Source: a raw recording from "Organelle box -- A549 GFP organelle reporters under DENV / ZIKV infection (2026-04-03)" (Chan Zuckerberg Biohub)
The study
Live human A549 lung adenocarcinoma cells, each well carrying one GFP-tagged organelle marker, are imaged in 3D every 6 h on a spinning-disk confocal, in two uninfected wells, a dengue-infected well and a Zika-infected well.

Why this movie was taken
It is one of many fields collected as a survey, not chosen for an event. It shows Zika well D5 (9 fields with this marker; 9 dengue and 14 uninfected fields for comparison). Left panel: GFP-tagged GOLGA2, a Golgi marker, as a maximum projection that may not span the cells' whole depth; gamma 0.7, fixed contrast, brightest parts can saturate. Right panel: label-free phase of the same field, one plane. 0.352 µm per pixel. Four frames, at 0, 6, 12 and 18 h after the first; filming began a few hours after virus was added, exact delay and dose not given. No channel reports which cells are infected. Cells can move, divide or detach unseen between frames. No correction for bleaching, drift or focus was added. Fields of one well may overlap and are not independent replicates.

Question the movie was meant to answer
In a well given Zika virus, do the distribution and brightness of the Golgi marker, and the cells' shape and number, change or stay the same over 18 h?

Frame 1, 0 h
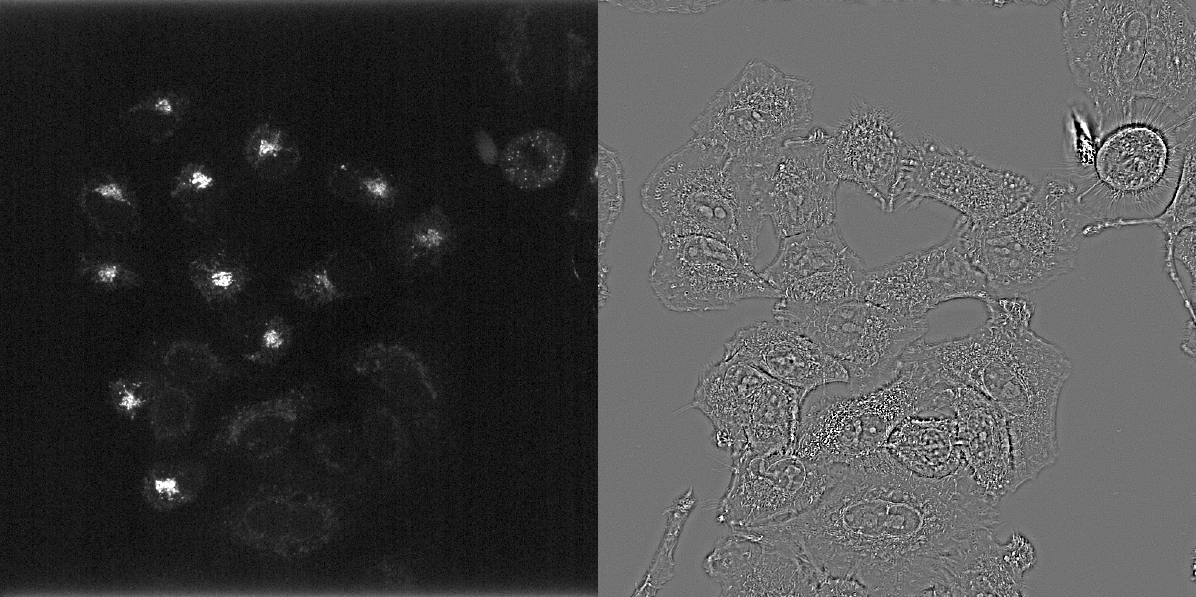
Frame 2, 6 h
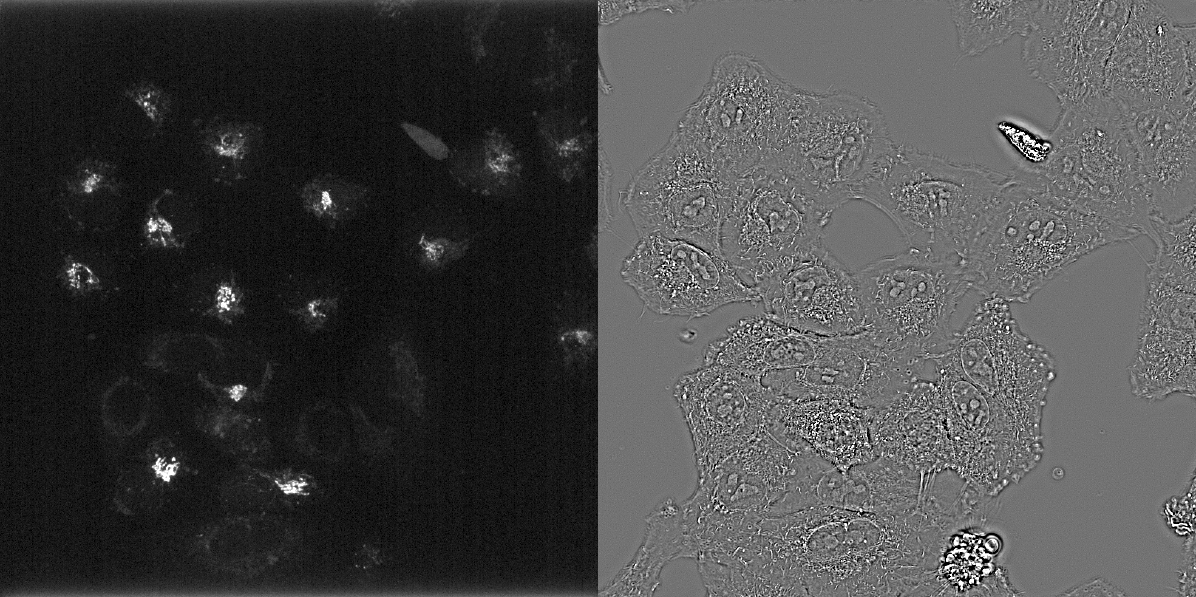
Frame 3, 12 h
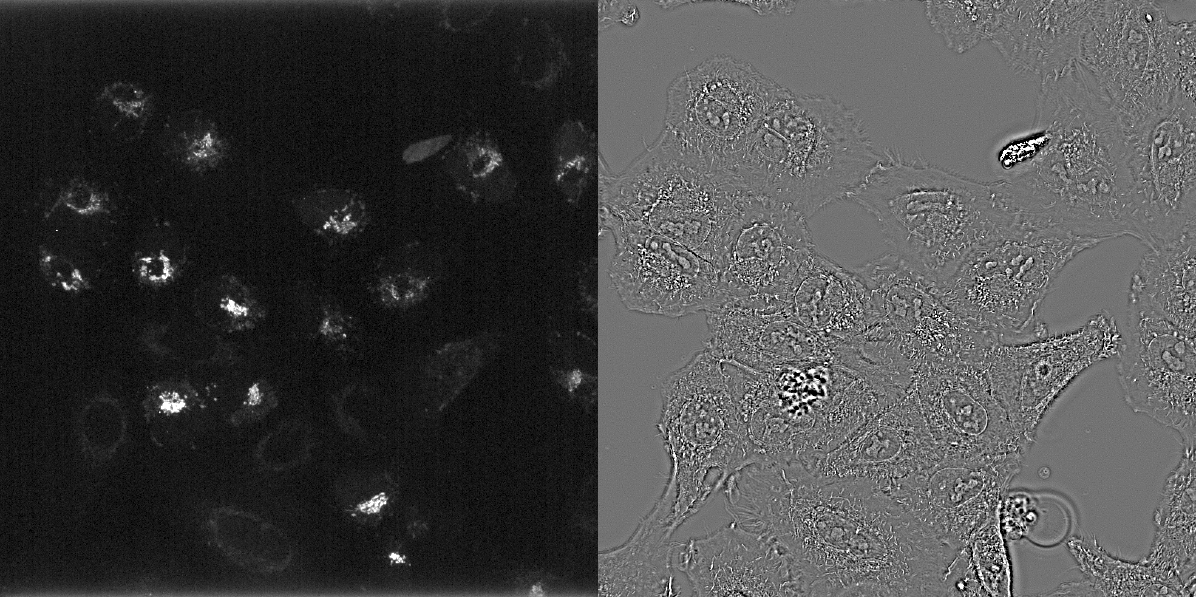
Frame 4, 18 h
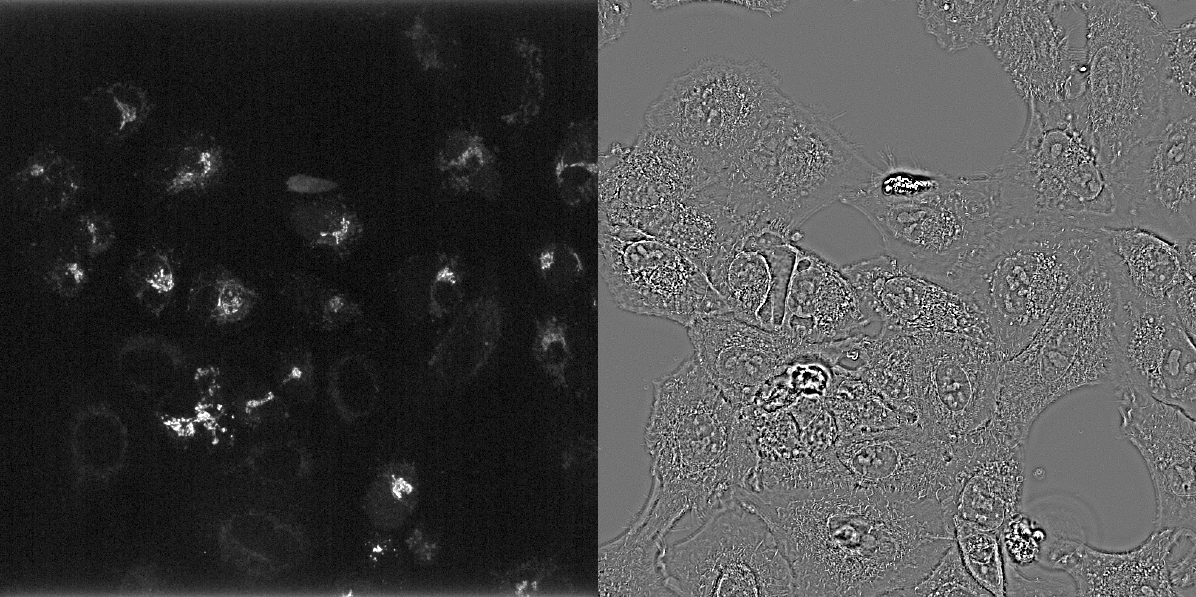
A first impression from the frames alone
Several Golgi open around a juxtanuclear hollow at 12 h, and at least one closes again. Seen: the left-hand cell shows a crisp GOLGA2 ring around a dark centre at 12 h and a dense cluster at 18 h; other cells show looser rings or arcs at 12 h. Established: Zika builds a toroidal ER compartment beside the nucleus in astrocytoma cells, and a Golgi encircling the centrosome also occurs in normal cells. Inference: a viral compartment, a centrosome-centred ring or a large vacuole could fill the hollow. Closure by 18 h fits a transient structure better than a steadily growing one. The Golgi spread, highest at 12 h and lower at 18 h, fits a transient wave, but four time points cannot establish one.

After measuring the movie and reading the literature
Golgi rings form beside nuclei in Zika well
In one Zika-treated well a few cells (5 of 72 Golgi scored, against 0 of 160 uninfected) have the Golgi bent into a ring around a smooth pocket beside the nucleus, resembling what is published for Zika's replication compartment in another cell line; no virus label was available to prove it.

Two things are not established: what fills the hollows, because no channel marks virus or ER, and whether rings as a group close again. Clear rings in the two Zika movies go from 4 of 33 Golgi at 12 h to 1 of 39 at 18 h, p=0.17.

What is seen is real. A resting A549 cell normally keeps its Golgi as one clump beside the nucleus. By 12 h the clearest cell here has a GOLGA2 ring about 3.9 µm in radius with almost nothing at the centre (centre/peak 0.07). Neighbours show looser rings or arcs, and one had opened by 6 h. In this field 2 of 17 Golgi at 12 h were scored clear rings and 4 partial.

The rings were scored again with GFP only, shuffled and rotated, in all 272 detections at 12 and 18 h. Clear rings: 5 of 72 Zika, 0 of 160 uninfected, 0 of 40 dengue (p=0.0026). Partial rings appear everywhere to some degree: 10 of 72 Zika, 2 of 160 uninfected, 5 of 40 dengue. An automatic hole detector agreed: four large holes, all Zika. Limits: one Zika well, so a well effect stands; detections are not independent; I had seen the fields before.

The hollow is smooth in phase, at a median 0.59 of its surround's texture, whereas 0.3-0.7% of random points beside uninfected Golgi are that smooth; two of nine hollows are only slightly smooth. The nucleus lies mostly to one side, though the clearest ring overlaps its edge.

In Zika-infected astrocytoma cells, fixed, the ER condenses beside the nucleus into a toroidal viroplasm and GM130 (the same protein) spreads over its surface and/or sits at its core (PMC8699624). I infer the same here at about 70%. What remains new is the arrangement in living A549 cells and the label-free pocket.

The 'transient' idea rests on one cell. It is a dense cluster at 18 h, its radius of gyration falling from 4.35 to 3.33 µm. A maximum projection cannot easily invent an empty ring, but it can hide one: this cell also changed shape, so a tilted or thickened ring could look closed. Another cell keeps its hollow, and median spread does not fall significantly (p=0.55 and 0.70).

So: a real rearrangement in a minority of cells of one Zika well, best read as a live example of known Zika biology. Full z-stacks, a second Zika well, the NCLN wells and dsRNA staining would decide it.

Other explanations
Ordinary centrosome-centred or cell-cycle Golgi opening, about 14%. For: normal Golgi loosens in S/G2 (PMC7290758); 2 of 160 uninfected Golgi were partial rings and one uninfected movie had two small holes of 16-26 px. Against: 0 of 160 clear rings; S/G2 Golgi extends along the nuclear envelope.
Well-to-well difference or generic stress/Golgi swelling, about 11%. For: single Zika well; Zika Golgi are broader overall (12 h p=1.9e-5), with a difference already at 0 h by one of two thresholds (p=0.02 and 0.11); dengue and Zika cause Golgi stress (PMC8648732). Against: stress is described as diffuse spread, not a ring round a smooth pocket; 17 uninfected Golgi exceeded 3.5 µm at 12 h with no clear ring.
Large vacuole, about 3%. Against: no sharp wall seen in phase.
Projection of a tilted ribbon, or nucleus under the ring, about 2% for the set. Against: a ring empty at its centre in a maximum projection requires little Golgi anywhere above or below within the projected depth; the nucleus is mostly to one side. Not excluded for A, whose ring overlaps the nuclear edge. For A's closure projection is a serious rival: A shows a bright edge halo and a changed shape at 18 h.

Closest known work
Nearest, PMC8699624 (passages opened): in Zika-infected SNB19 astrocytoma cells, fixed and stained for GM130 (= GOLGA2), the Golgi changes from one unit to a dispersed structure on the surface and/or at the core of a toroidal juxtanuclear viroplasm; mature viroplasms in 23% of infected cells at 12 h and 79% at 24 h; dengue slower (48 h). Same: virus, marker, place, general arrangement. Differs: cell line, fixed Golgi staining, infection identified. Left as new here: the arrangement in living A549 cells, the smooth pocket in label-free phase, and one cell followed from clump to ring to clump.
PMC13517270 (passages opened): same group and arrangement, also around an NS3-only structure; fixed SNB-19.
PMC10754076 (passages opened): live ER imaging; small Zika compartments disappear while a perinuclear main one is established. Golgi only in general terms in the passages found.
PMC8648732 (passages opened): GM130 expansion or diffuse spread in dengue and Zika infection; no ring in the passages read.
PMC7290758 (passages opened): uninfected RPE1 cells, cell-cycle changes of the Golgi.
PMC8435300 (abstract only): Golgi barely visible by EM in Zika-infected glioblastoma cells.

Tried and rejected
Population wave peaking at 12 h: spread not significant in either Zika movie under either threshold; ring counts p=0.17 and 0.09 in the fuller scoring. My earlier 6 of 39 v 1 of 50 (p=0.04) came only from high-scoring candidates and did not hold up.
Ring score alone: its top 60 come from every movie (27 Zika, 15 dengue, 18 uninfected) and include dividing or dying cells. It missed D at 12 h, so that scan was not complete; the fuller rescoring replaced it.
'No ring-like Golgi in uninfected cells': wrong once all were viewed; 2 of 160 are partial rings.
Saturation or blur as cause: few saturated pixels; the blurred frame (uninfected1_6, 6 h) has no ring.
Spread as a Zika-only effect: dengue spreads similarly from 6 h (2.65, 3.29, 3.96, 3.78 µm).
Phase pocket persisting at 18 h in A and B: inside v surround 59.6 v 58.2 and 59.3 v 72.5, not smooth; the sampled point may miss the pocket, so undecided.
One literature search on other flaviviruses returned nothing relevant.

